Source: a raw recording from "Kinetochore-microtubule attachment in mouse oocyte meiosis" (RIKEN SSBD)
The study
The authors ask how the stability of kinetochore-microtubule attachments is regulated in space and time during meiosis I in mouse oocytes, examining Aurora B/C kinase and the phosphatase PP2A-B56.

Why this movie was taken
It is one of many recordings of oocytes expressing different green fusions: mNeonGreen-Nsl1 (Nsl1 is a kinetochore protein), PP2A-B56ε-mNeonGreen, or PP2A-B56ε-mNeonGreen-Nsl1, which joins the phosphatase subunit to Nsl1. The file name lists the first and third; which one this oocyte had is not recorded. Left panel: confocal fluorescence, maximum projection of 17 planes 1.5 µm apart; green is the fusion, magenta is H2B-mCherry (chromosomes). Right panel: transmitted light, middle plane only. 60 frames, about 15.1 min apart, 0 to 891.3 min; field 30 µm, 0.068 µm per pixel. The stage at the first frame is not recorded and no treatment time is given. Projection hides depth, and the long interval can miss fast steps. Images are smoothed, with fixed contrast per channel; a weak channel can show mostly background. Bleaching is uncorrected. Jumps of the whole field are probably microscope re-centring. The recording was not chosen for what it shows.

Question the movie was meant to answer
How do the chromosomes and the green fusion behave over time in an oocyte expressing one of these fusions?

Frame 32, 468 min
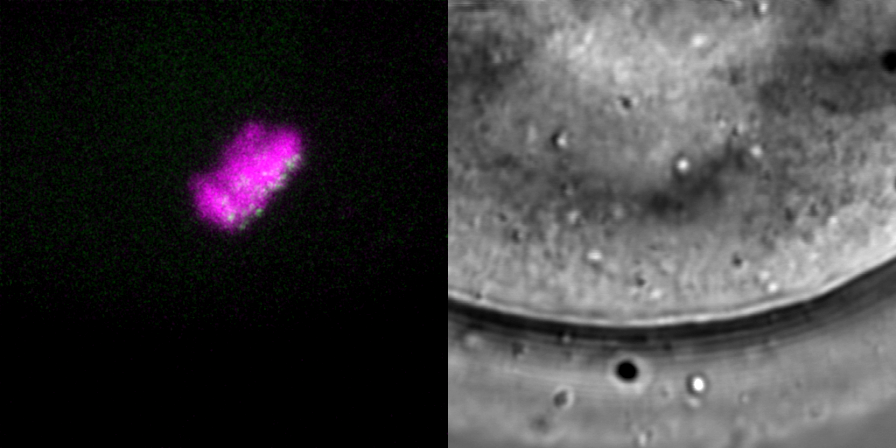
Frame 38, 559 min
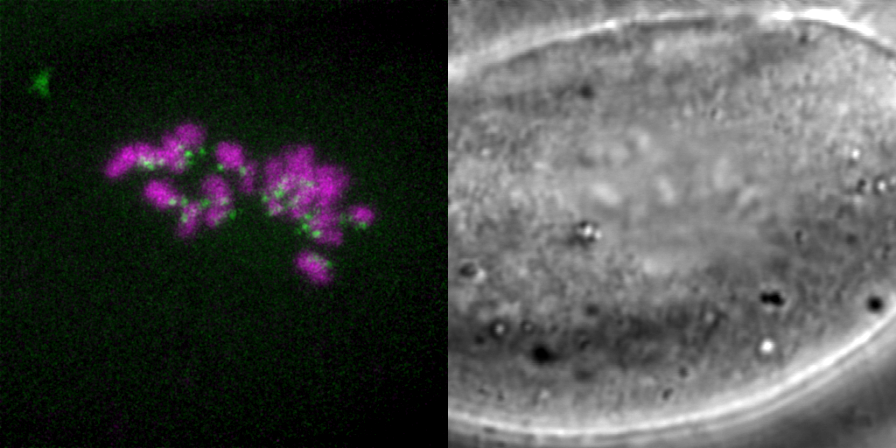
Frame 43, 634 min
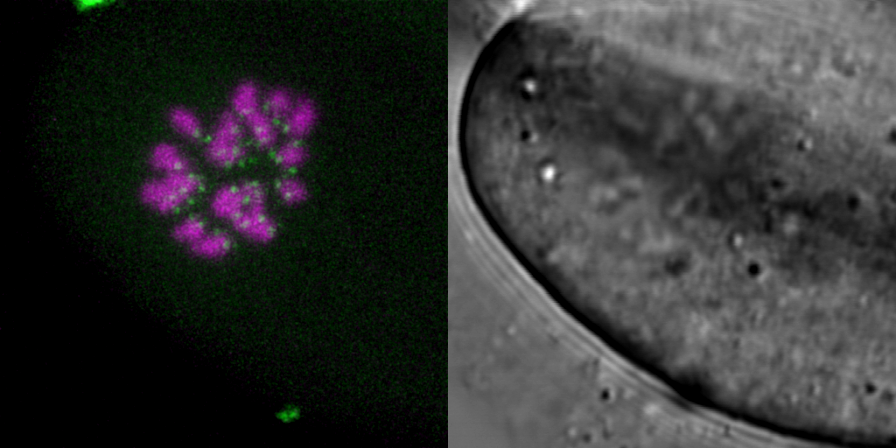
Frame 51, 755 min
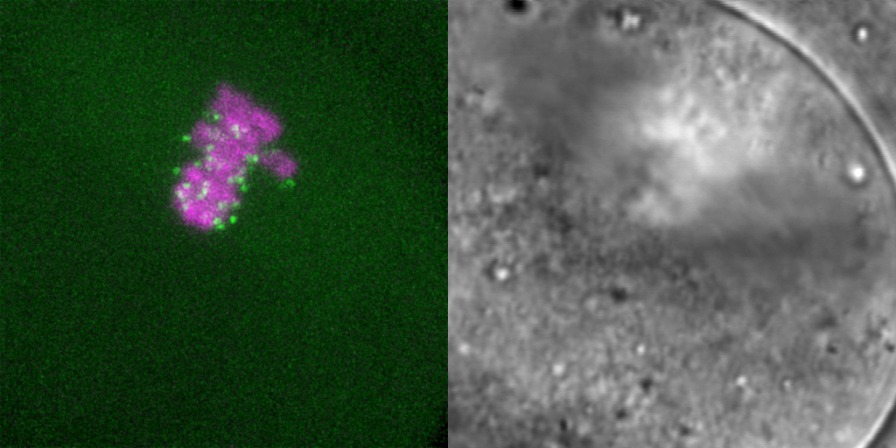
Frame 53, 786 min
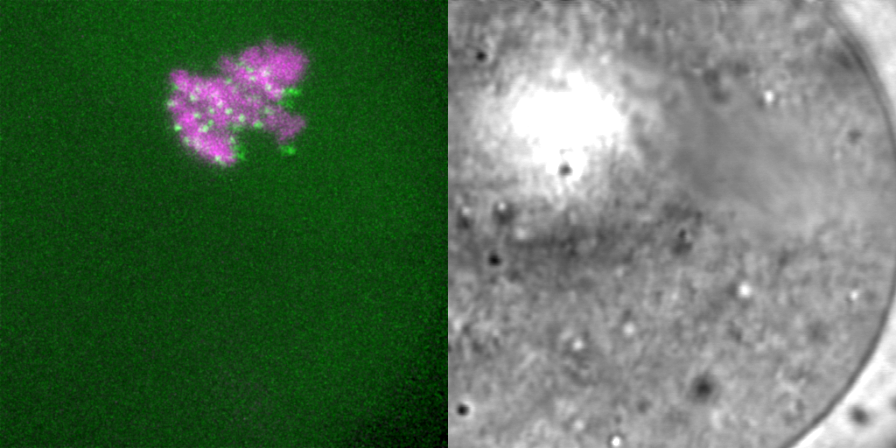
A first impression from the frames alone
Meiosis I appears to give two large daughters, each with a metaphase-like chromosome set. Seen: a boundary cuts in about 20 µm below the surface at 453 min and recurs on the same side; the enclosed body is about 25 µm thick. Its chromosomes disperse, congress and stay together, and a second set appears at 801 to 816 min as a bar of similar size. Established: mouse oocytes normally extrude a small polar body. Inference: the division was near-symmetric and the daughter has enough cytoplasm for spindle assembly. The other body was never seen whole.

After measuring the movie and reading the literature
Oversized first polar body, probably with its own plate
In one of four filmed mouse oocytes, the first meiotic division seems to have cut off an unusually large piece, and both halves of the chromosomes later lined up again in bars, but the film does not prove that the two bars lay in separate cells, and such divisions are already known.

A mouse oocyte normally ends meiosis I by carrying its spindle to the surface and pinching off a small polar body. The reader proposed that this oocyte instead made two large daughters, each with a metaphase.

First, what is missing. Separate daughters need a membrane between the two chromosome bars, and near-equality needs two volumes. Neither is available. In 2 of 2 frames that show both bars (54, 55), transmitted-light profiles between them have no step, while the same test finds all six visible boundaries tried elsewhere. A green-channel version fails its own positive control. Cells overlapping in depth would escape the single transmitted plane, and the fluorescence projection could place two overlapping cells inside one outline, so this weakens the two-cell claim without refuting it.

What is seen, in 1 oocyte. At 438 min the halves have parted with the midzone roughly 15 µm inside the surface. The half then followed is the near-surface one, its kinetochores facing the cortex: the polar-body side. A deep boundary appears at 453 min, recurs, and closes to a rounded tip, unlike a fold. The body is 28-29 µm thick and about 41-51 µm long by extrapolation. With unseen depth that is about 7-22% of an assumed 70-75 µm oocyte: an oversized polar body, not a shown half. Inside it the chromosomes compact, scatter, gather and form an edge-on bar beside a granule-free, striated zone. A second bar of similar length appears at 801-816 min with 11 and 18 kinetochore-like spots, against 31 and 29 in the followed set.

None of 3 other movies shows two bars. L2 also has a large polar body, 26.5 x 30 µm, but its chromatin clumps or scatters; L10's bodies are about 12 x 13 µm; L9 cannot be sized. Conditions are unrecorded, so nothing can be attributed to the fusion, and no cause is tested.

The source paper could not be reached; its record is silent. The nearest paper opened, PMC4074394, describes large polar bodies and two-cell-like metaphase II oocytes whose halves each extrude a second polar body. PMC3256179 ties equal daughters to central anaphase and reports furrow regression in 7.5% of controls, the main rival here. PMC6168559 links polar-body size to midzone position, with enlarged bodies in 14% of mock-depleted oocytes. What remains is one more instance, viewed live: about 65% for an oversized polar body with its own plate, about 22% for regressed or incomplete division.

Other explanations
(a) Furrow regression or incomplete division, so that both bars share cytoplasm at least for a time: about 22%. For: no boundary step between the bars, 2 of 2 frames. Against: boundaries at frames 58 and 60; depth overlap would look the same. Furrow regression is reported in 7.5% of control oocytes (PMC3256179).
(b) A surface fold, with the real polar body small and elsewhere: about 5%. Against: the boundary closes to a rounded tip in frames 42-48, and both chromosome halves are accounted for by the bars.
(c) The microscope switched sets and the followed body is the egg: about 5-8%. Against: kinetochore side and surface distance are continuous over frames 30-33, but the interval is 15 min.
(d) The second bar belongs to a neighbouring oocyte: under 3%. Against: same projected green outline, which falls to zero outside.
Cause of large size (fusion over-expression, maturation inhibitor, compression, spontaneous) cannot be told apart.

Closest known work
Nearest, PMC4074394 (opened passages): DMSO-matured mouse oocytes give large polar bodies and '2-cell-like MII oocytes'; after sperm injection each half extrudes a second polar body. Same: oversized MI products, both meiotically competent. Differs: drug-induced, and no live kinetochore marker in the passages read. 
PMC3256179 (opened passages): raised cAMP gives two similar-sized daughters after central anaphase, filmed live; furrow regression in 7.5% of controls. Differs: drug-induced; the passages read concern symmetry, not second plates.
PMC6168559 (opened passages): polar-body size follows midzone position and post-anaphase migration; enlarged polar bodies in 14% (9 of 64) of mock-depleted and 49% of Mos-depleted oocytes. Its reference list names ECT2-depleted oocytes with two metaphase II spindles (rival a) and symmetric division giving twin embryos; titles only, not opened.
PMC8962687 (not opened, abstract only): LRRK2 depletion gives large polar bodies.
Left as new: only a live, kinetochore-marked view in one oocyte; no new kind of event.

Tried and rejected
Green profile as a membrane test: flat between the bars, but nearly flat across five of six visible boundaries too, so it tests nothing. Transmitted-light profile: passes its positive control and finds no boundary between the bars, which lowered the two-cell reading. Dying second set without kinetochores: rejected, 11 and 18 spots present but weaker; the spot detector also found none on the partial far set in frame 30, so lying near the edge of the imaged depth may explain weakness. Volume kept only as a range. Chromosome counts in the second set: not possible in projection.

